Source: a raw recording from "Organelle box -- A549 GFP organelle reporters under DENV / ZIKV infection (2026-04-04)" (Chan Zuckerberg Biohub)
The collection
Live human lung adenocarcinoma A549 cells, each well carrying one GFP-tagged organelle marker, were imaged in 3D on a spinning-disk confocal, uninfected or after adding Dengue or Zika virus. It allows organelles and cell shape to be compared across conditions. This marker has one well per condition; fields of one well may overlap and are not independent replicates.

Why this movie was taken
It is one of nine fields from the Zika virus well, A6, and was not chosen for what it shows. Left: GFP-tagged PNPLA2, used as a lipid droplet marker, as a maximum projection that may not span the cells' whole depth, with gamma 0.7 and fixed contrast; the brightest parts can saturate. Right: label-free phase reconstructed from brightfield, one plane. Scale 0.352 µm per pixel. Five frames, at 0, 6, 12, 18 and 24 h after the first; filming began a few hours after virus was added, exact delay and dose not given. No channel shows which cells are infected. Cells can move, divide or detach unseen between frames. Bleaching, drift and focus are uncorrected.

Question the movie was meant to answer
Over 24 h in the Zika virus well, do the PNPLA2-GFP signal, its distribution, and the cells' shape and number change, and if so how and when?

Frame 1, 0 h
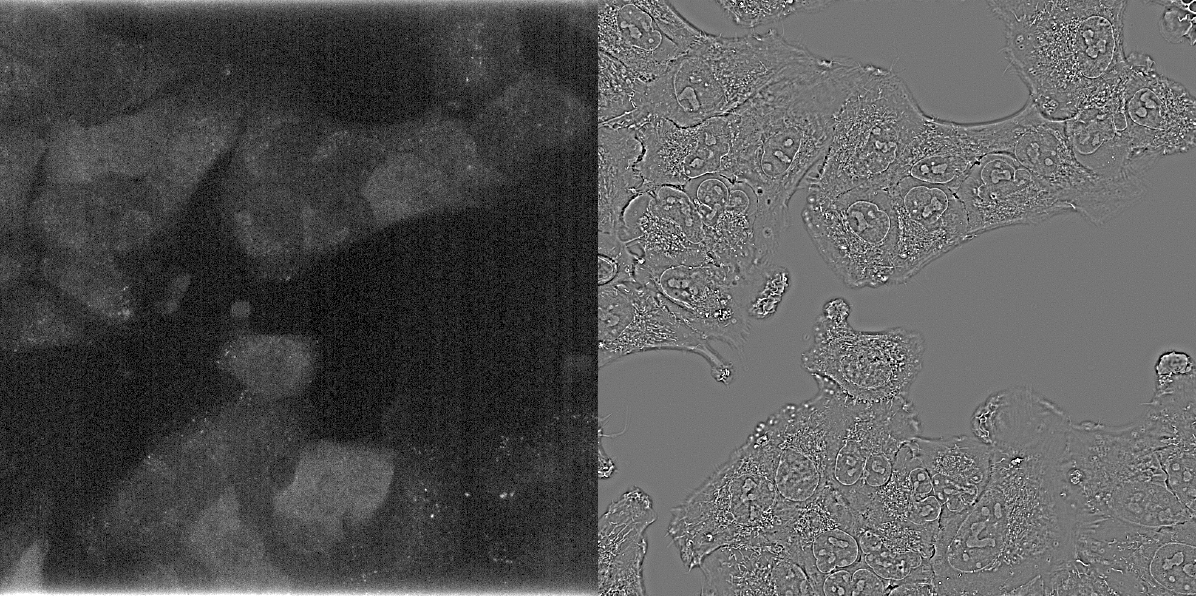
PNPLA2 (adipose triglyceride lipase) makes the first cut in stored triglyceride, freeing fatty acids for membrane synthesis, signalling or mitochondrial oxidation. In other cells it reaches lipid droplets from the ER, and some groups also report a cytosolic pool [PMC3138737]; ABHD5 activates it and G0S2 restrains it [PMC3198459]. Zika virus builds its replication sites from ER membrane, where droplets also form, and in hepatoma cells it shrinks droplets and lowers their triglyceride without changing PNPLA2 protein [PMC9667116]. The experiment therefore asks whether the lipase pool or its placement shifts as infection could proceed, and whether cells round up or are lost.

At this first time point, most of the tagged lipase is spread diffusely through the cells, with sparse puncta. The brightest puncta lie in the thin, flat cells of the lower island; weaker ones collect near the free edges of islands. They are probably lipase on droplets, though no neutral lipid stain confirms it. The phase-dense granules are far more numerous than the puncta, so they must include other organelles or droplets carrying little tagged enzyme. Neighbouring cells differ in diffuse signal, most likely through unequal expression or thickness, and this cannot identify infected cells.

The A549 cells form spread, cohesive islands with clear nuclei and prominent nucleoli, and leave about a third of the field bare. Several small granular knobs sit at the ends of cell extensions, so they are probably folded or retracting edges of living cells; the few detached ones may be cell fragments. Widespread cytopathic damage is not evident.

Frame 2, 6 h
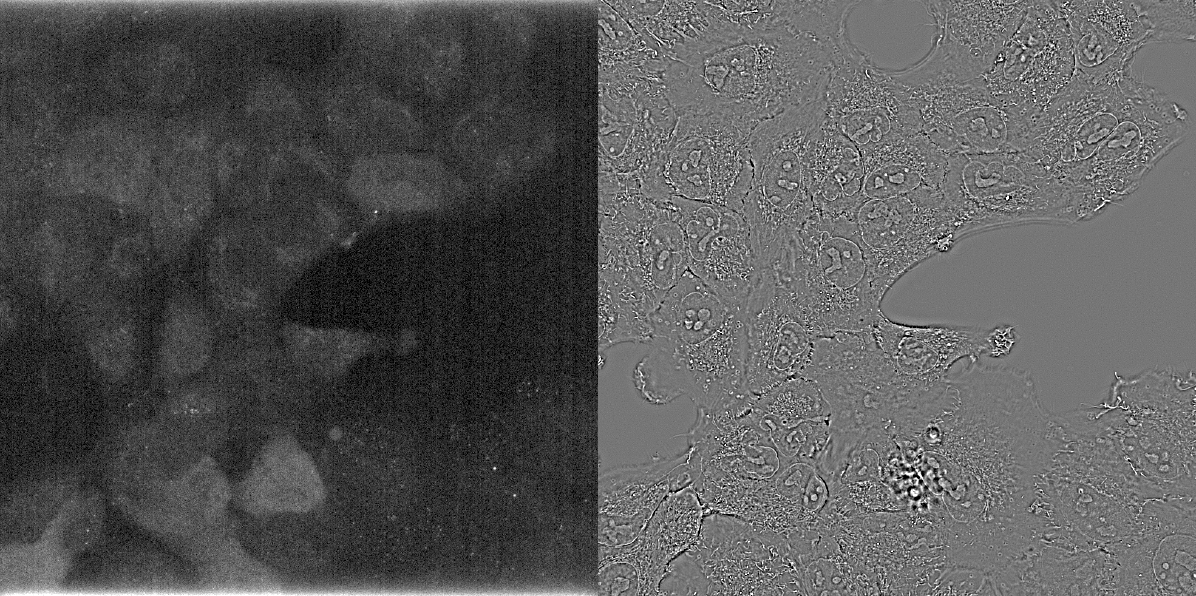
The A549 cells are still spreading and migrating, which argues against widespread cytopathic collapse at this stage. The upper and lower islands have joined across much of the bare substrate that separated them, and a broad, thin lamella extends into the remaining gap; bare substrate has fallen from about a third to a fifth of the field. Most nuclei and nucleoli remain distinct. Movement into the field or unseen divisions could contribute to the added coverage.

PNPLA2 remains mainly diffuse and is only slightly fainter, by roughly a tenth on average, in both the upper and the lower island. Uninfected fields also dim slightly over this interval, so flattening or bleaching is a simpler reading than a virus-driven loss of enzyme. Many puncta along former free edges are no longer evident, while a small cluster lies inside the joined tissue and the flat cells of the lower island keep scattered fine puncta. Lipase may have left droplets, or droplets may have moved or been consumed; six-hour sampling cannot decide.

A new cluster of refractile globules in the lower island has no matching cluster of PNPLA2 puncta. It is probably a vacuolated cell or dying-cell debris, and does not by itself indicate infection.

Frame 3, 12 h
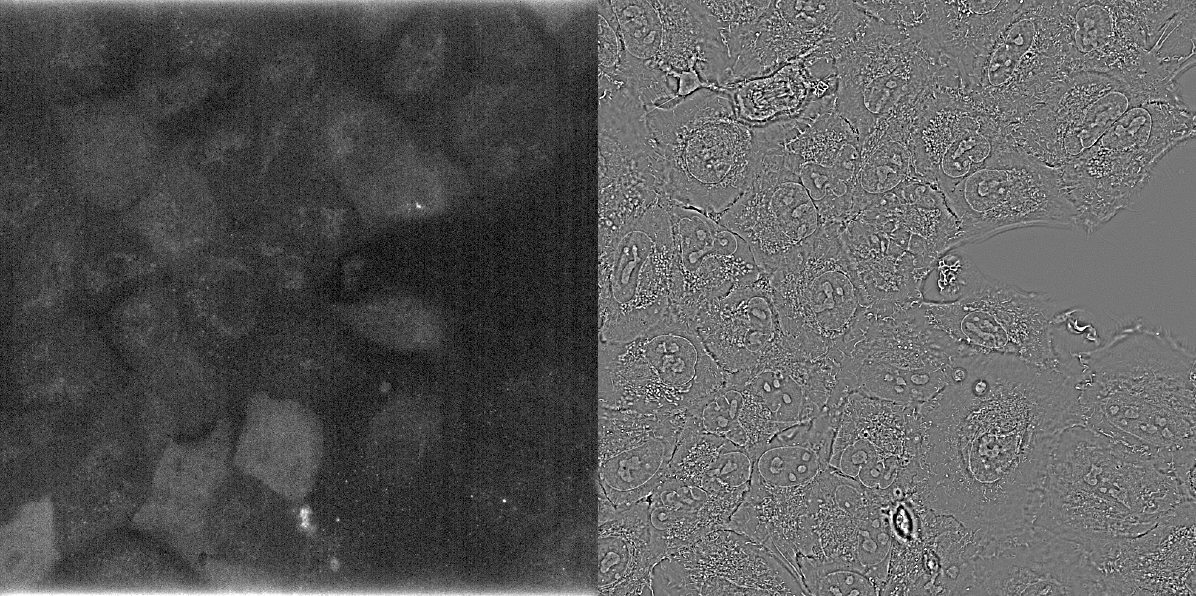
The A549 sheet keeps closing: the round hole at the upper margin and the notch on the opposite side from the main gap are now filled, and cells have advanced into that gap, leaving under a tenth of the field bare. Most nuclei and nucleoli stay distinct, so spreading still outweighs cell loss.

Individual cells nevertheless change sharply. One cell in the upper island has contracted into a phase-dense body with stringy processes; it may be dying, but rounding to divide or re-spreading afterwards would also leave such fibres, and its PNPLA2 stays weak and diffuse. In the lower island the globule cluster is gone, and a compact refractile body lies nearby, probably its condensed remains. This body coincides with the largest new patch of bright PNPLA2-GFP signal, which therefore more likely reflects concentrated protein or autofluorescence in debris than lipase recruited to droplets in a healthy cell. Neither event can be assigned to Zika virus.

In living cells PNPLA2 stays mainly diffuse, with faint perinuclear patches in several cells that may be ER-rich cytoplasm. A few isolated foci are as bright as the debris: one in a flat cell of the lower island, and one near the free edge of an upper-island cell that otherwise looks healthy. These are probably lipase on droplets, but the small interior cluster from 6 h is no longer evident and puncta overall have not increased, so no general shift onto droplets appears.

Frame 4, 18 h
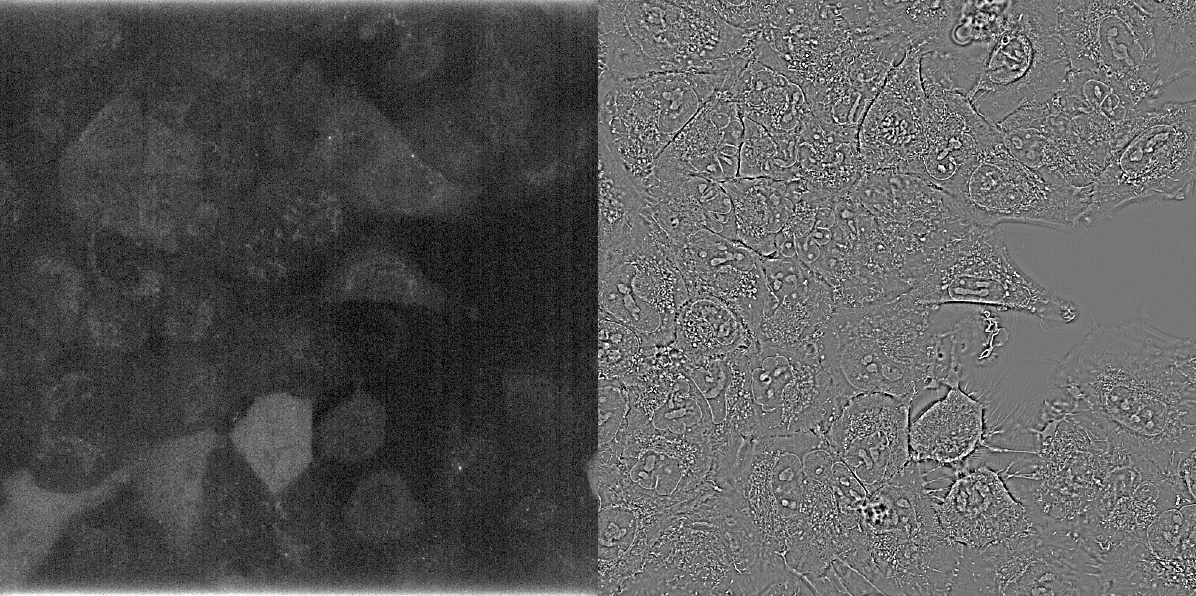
Two A549 cells beside the gap are probably daughters re-spreading after an unseen division. Where a very large, flat cell lay at 12 h, there are now two compact neighbours of similar size, with thin retraction fibres and matching diffuse PNPLA2 signal. Compaction would put more enzyme in the light path without new synthesis. Contraction of two separate stressed cells remains possible. The vacated area has reopened part of the gap while other edges advanced, so net closure has paused.

Damage is now building alongside probable division. A granular, blebbed body and a shrunken cell lie near the upper margin, and a new cluster of refractile globules lies in the tissue on the side away from the gap. Coarse, high-contrast structure in the cells has more than doubled since 12 h; two other fields of this well show the same rise, whereas three uninfected fields stay low. This fits the start of virus-related injury, though no marker identifies infected cells. The contracted cell in the upper island has gone without clear debris, so it may have re-spread or detached.

The intense PNPLA2 signal in the lower debris has nearly vanished, supporting the view that it was not stable recruitment to droplets. PNPLA2 remains mainly diffuse. Perinuclear granular patches are somewhat clearer, including arcs beside the nucleus of the gap-edge cell, but cell reshaping or focus could explain this.

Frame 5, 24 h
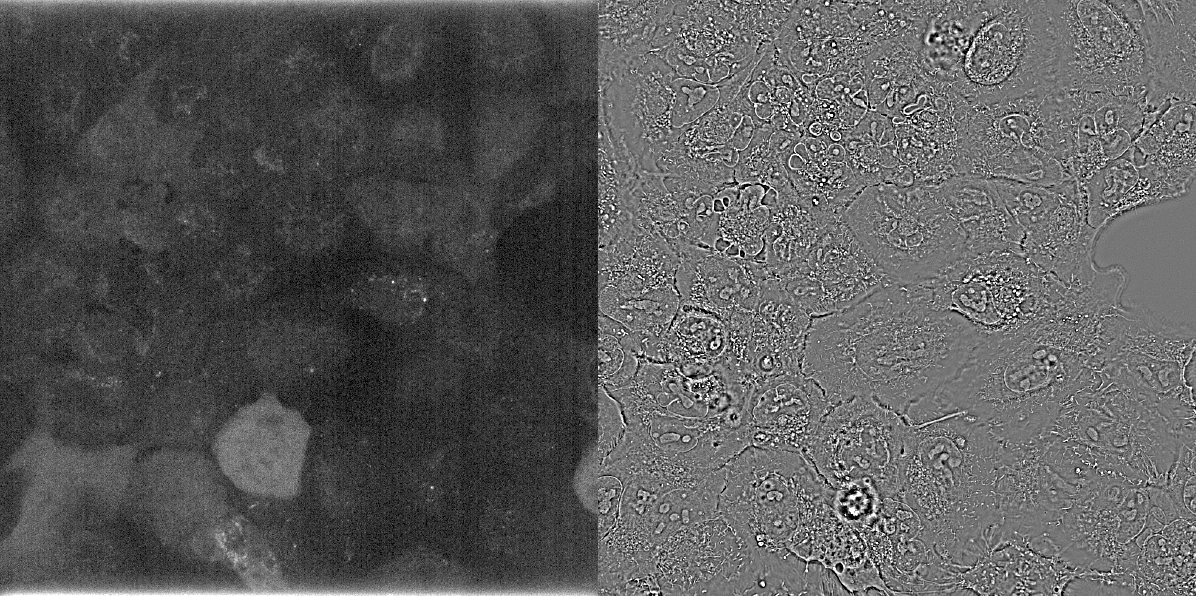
Damage now spreads through the A549 sheet even as it keeps closing. In the upper sheet one cell is ringed by large, rimmed vacuoles around a granular centre, and neighbours contain smaller rimmed loops that may be vesicles or lobed nuclei; shrunken cells and refractile bodies lie on the side away from the gap and in the lower island. PNPLA2 is dim inside most of the large vacuoles, so they are probably fluid-filled rather than lipid droplets coated with lipase. Zika virus causes ER-derived vacuoles and paraptosis-like death in other cells [PMC6971992]. Similar vacuolated cells and a similar rise in coarse structure appear in two other fields of this well, but not in three uninfected fields that closed at least as far, so crowding alone is an unlikely cause.

Only a rounded bay, about 3% of the field, remains bare. The two compact cells beside the former gap are no longer evident: spread cells with much weaker diffuse PNPLA2 occupy their place. This fits daughters flattening after division, though identities are uncertain across six hours.

The former gap-edge cell, or one that replaced it, is now compact and densely granular, with bright PNPLA2 puncta around its nucleus. Lipase has probably concentrated on droplets there, but lysosomal autofluorescence is possible. A contracted cell in the lower island also has bright granular signal, more likely a sign of stress or dying.

Most cells still keep PNPLA2 diffuse; the clearest redistribution is late and confined to a few cells. A virus effect on cell structure is likely but not proven, with one well per condition and no infection marker.

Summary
PNPLA2 cuts stored triglyceride to free fatty acids. In other cells it reaches lipid droplets from the ER, with a cytosolic pool also reported [PMC3138737]. Here the A549 cells keep most of the tagged lipase diffuse for 24 h, with sparse puncta that are probably on droplets.

At 0 h the cells form separate islands and a third of the field is bare. By 6 h the islands have joined, and by 12 h spreading, probably aided by unseen divisions, leaves about 8% bare. At 18 h two compact neighbours beside a partly reopened gap are probably re-spreading daughters. By 24 h only a small bay, about 3%, remains.

Damage is sporadic until 12 h, with one globule cluster that condenses. It builds by 18 h, with a blebbed body, a shrunken cell and new globules, and is widespread by 24 h, when vacuolated and shrunken cells occupy several parts of the sheet. PNPLA2 dims slightly in both islands by 6 h, as it does in uninfected fields. At 24 h one compact, granular cell has clear perinuclear puncta, and a contracted cell elsewhere is brightly granular.

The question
Cell shape and coverage change clearly. The sheet closes, as do three uninfected fields, so closure is not a response to virus. Late injury differs: coarse, high-contrast structure covers about 0.5% of this field at 0 h, 1% at 12 h, 2.4% at 18 h and 4.3% at 24 h. Two other Zika fields reach about 5%, while three uninfected fields end below 1%. Vacuolated cells of this kind appear only in the Zika fields compared. Net cell number probably rises, but migration and unseen divisions or losses prevent a firm trend.

PNPLA2 distribution changes modestly. Puncta fade from 0 to 12 h, as they do in the uninfected fields; perinuclear patches become somewhat clearer by 18 h, and strong granular signal appears in two cells at 24 h. No large change in overall abundance is seen; flattening, focus and bleaching limit that reading. A virus effect on cell structure is likely, and one on PNPLA2 is not shown. These fields come from one well per condition, and no channel marks infected cells.

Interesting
1. One cell in the lower island, or successive cells there, keeps unusually bright diffuse PNPLA2 in all five frames, ending about a fifth brighter than it began. This could be stable high expression, and it argues against severe uniform bleaching. I am fairly confident of the pattern, less so of the cell's identity. Frequent tracking, a volume marker and PNPLA2 staining would test it.

2. The compact cell at 24 h has PNPLA2 puncta where phase-dense granules surround its nucleus. Lipase recruitment to droplets during stress is possible, but lysosomal autofluorescence is an alternative; my confidence is low to moderate. Neutral lipid dye, LAMP1, an untagged control and viral antigen staining would separate these. An ATGL inhibitor would test whether lipolysis matters.

3. One upper-sheet cell at 24 h is ringed by large, rimmed vacuoles, most of them dark for PNPLA2, so they are unlikely to be lipase-coated droplets. Zika virus induces ER-derived vacuoles and paraptosis-like death in other cells [PMC6971992], and matching cells occur in two other Zika fields but not in three uninfected ones. I am confident of vacuolation and moderately confident that infection drives it. ER and endosome markers, NS3 staining and replicate wells would test it.

